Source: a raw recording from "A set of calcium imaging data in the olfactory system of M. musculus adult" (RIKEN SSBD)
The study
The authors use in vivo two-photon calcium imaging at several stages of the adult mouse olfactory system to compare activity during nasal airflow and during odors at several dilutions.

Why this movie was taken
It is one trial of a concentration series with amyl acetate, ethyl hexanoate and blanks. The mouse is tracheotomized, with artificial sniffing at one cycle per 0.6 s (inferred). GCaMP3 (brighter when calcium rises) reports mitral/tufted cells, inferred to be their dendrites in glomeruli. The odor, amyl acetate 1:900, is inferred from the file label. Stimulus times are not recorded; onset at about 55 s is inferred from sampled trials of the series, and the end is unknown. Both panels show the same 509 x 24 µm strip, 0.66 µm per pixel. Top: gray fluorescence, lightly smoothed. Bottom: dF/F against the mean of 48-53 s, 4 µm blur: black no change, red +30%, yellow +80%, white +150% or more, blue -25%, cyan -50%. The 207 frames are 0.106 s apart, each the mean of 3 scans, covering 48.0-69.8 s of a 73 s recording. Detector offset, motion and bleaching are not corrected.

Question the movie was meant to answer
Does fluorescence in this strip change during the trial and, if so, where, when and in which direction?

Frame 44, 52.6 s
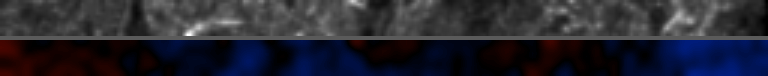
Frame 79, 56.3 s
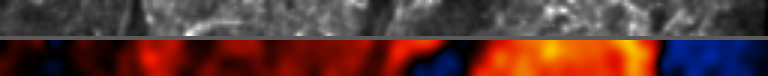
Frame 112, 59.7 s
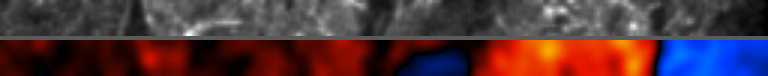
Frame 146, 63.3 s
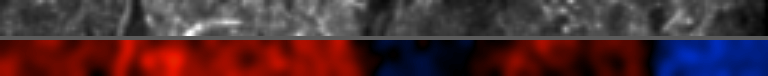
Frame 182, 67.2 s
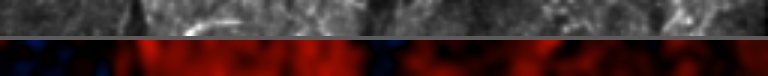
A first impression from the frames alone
Sustained decrease with a reduced airflow swing, sharply bordered against the strongest excited patch. Seen: signal falls to 15-25% below the pre-odor mean and does not recover between sniffs, while the patch across a narrow gap is 40-80% up. The notes measure the sniff swing as roughly halved, and both measures recover after about 62 s. Inference: odor may suppress ongoing airflow-driven input, for example by antagonising receptors, by presynaptic inhibition or by lateral inhibition. Losing mean and modulation together is what removing a rhythmic drive would do. A multiplicative loss of 15-25% from defocus would shrink the swing only by a similar fraction, not by half.

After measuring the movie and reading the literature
Amyl acetate halves one region's airflow rhythm
In one region at the end of the strip, probably a single olfactory glomerulus, activity that rises with every artificial sniff of plain air fell to about half in both amyl acetate trials, but not in the no-odor trial or in either trial with a second odor.

What cannot be tested comes first. No trial stops the airflow, and the files hold no airflow trace, sensory-terminal signal or inhibitor. The cause of what follows is therefore open.

Before odor, the last region of the strip brightens with every artificial sniff. In amyl acetate 1:900 its mean falls by about 18% in the movie's own scale and its sniff-locked swing falls from 5.04 to 2.54 units. All nine odor cycles lie below all twelve pre-odor cycles in both measures. Swing returns fully by 66-70 s and mean to 0.97. The observation is confirmed. The same holds in 9 of 9 cycles of amyl acetate 1:100. It does not generalize cleanly: ethyl hexanoate 1:900 lowers the mean (9 of 9 cycles) but rarely takes the swing outside its pre-odor range (1 of 9), and ethyl hexanoate 1:300 does not differ from the blank. The halving is thus a finding in 2 of 4 odor trials, both amyl acetate, in one region of one mouse.

The first reader's argument against defocus holds: equal loss of mean and swing would need an offset well above the darkest pixels. Spilled light would only hide suppression. Frame averaging and smoothing act equally before and after odor.

Airflow change is the rival least well excluded. The blank dips too, with a momentary drop as large as odor's first-sniff drop, so only the sustained halving is credited to odor. Another airflow-locked band keeps its swing in both amyl acetate trials (0.93, 1.02), but it is also excited by that odor and loses half its swing with ethyl hexanoate. It is an imperfect monitor.

The remaining rhythm peaks about 60 ms earlier in both amyl acetate trials (9 of 9 cycles each). Smaller advances in the blank and in ethyl hexanoate 1:300 show that this shift is not specific to suppression.

Losing mean and swing together is what a partial loss of rhythmic drive would do, so the reader's idea is compatible with the data. The inferred floor comes from the same numbers and is no independent test. The sharp border against an excited patch does not show that the patch causes the fall; in ethyl hexanoate 1:900 the region falls mildly without that patch being excited. Receptor-level and circuit inhibition remain unseparated.

Suppressed mitral/tufted glomeruli are known; the nearest paper opened is PMC8059884, where suppression usually accompanies reduced glutamate input. What is left is a measured loss of airflow rhythm in one region, possibly already in the source paper, which could not be read.

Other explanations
1. Defocus or dimming. Needs equal fractional loss of mean and swing after removing the offset. Equality would need an offset of about 12.7 units above display black; the darkest pixel is 2.7 and darkest column 4.7. In dF/F-panel terms it needs about 65% of R's brightness to be offset, while black point plus darkest pixel is about 44%. Pattern kept, no shift. About 3%.
2. Airflow or valve change. Against it: another airflow-locked band keeps its swing in both amyl acetate trials (0.93, 1.02). For it, or weakening that control: the band is itself excited by amyl acetate; in both ethyl hexanoate trials it loses half its swing (0.49, 0.52) with large phase changes, and in the blank it falls to 0.86. So the band is an imperfect airflow monitor. The blank's dip in R reaches -14%, as large as the first-sniff drop with odor, so that first drop is not shown to be odor. As sole cause of the sustained halving about 10%; as a contributor, likely.
3. Light spilling from the strong patch. Removing 0-20% makes suppression larger (swing 0.51 to 0.40) and keeps the phase advance. Rejected.
4. Blood absorption. Multiplicative, as in 1, and slow; onset is within a frame of excitation. About 3%.
5. Indicator nonlinearity. May inflate the loss; not testable here.
6. Bleaching. Rejected by recovery.

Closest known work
Nearest opened: PMC8059884 (passages). Suppressive mitral/tufted glomerular calcium responses, nearly always with a fall in glutamate input; causes offered include reduced input, receptor-level inhibition and loss of external tufted drive. Same: glomerular suppression, with part of the work in tracheotomized anesthetized mice. Left as new: only the measured loss of a clean-air sniff rhythm and its earlier peak in one region, which the passages read do not give.
PMC6597857 (passages): odor-evoked and clean-air suppression of mitral and tufted cells, seen when ongoing activity is high. Single slow inhalations, cells.
PMC11908152 (passages): odor-suppressed mitral/tufted glomeruli, some moving from suppression to excitation with concentration. Awake mice, no airflow rhythm.
PMC7335155 (passages): inhibitory responses of sensory neurons mentioned; focus on mixtures.
PMC13116878 (passages): airflow contributes to basal glomerular activity.
Economo 2016 (PMC6474342): tried, not in the open collection; known by title.

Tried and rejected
Defocus, drift, spill-over, bleaching, repeated frames, saturation and choice of gamma were tested. Averaging: each frame is the mean of 3 scans, 5.6 frames per sniff cycle; this damps the swing equally before, during and after odor and cannot create a halving that reverses. The light smoothing and 4 µm blur cannot carry change across the strip, but the 24 µm strip cannot show the region's full outline. The excerpt omits 0-48 s, so slower earlier drift is unseen. No rising dose effect: amyl acetate 1:100 and 1:900 are about equal, ethyl hexanoate 1:300 is weaker than 1:900. The blank is offset by about 1.7 native pixels from the odor trials and R is brighter there, so it is not a perfectly matched plane. A second blue corner (columns 138-155) had mean ratio 0.88 here, 0.96 in amyl acetate 1:100 and above 1 in ethyl hexanoate, mixed with adjoining excited tissue, and was not pursued. A check failed on syntax; two searches were refused.

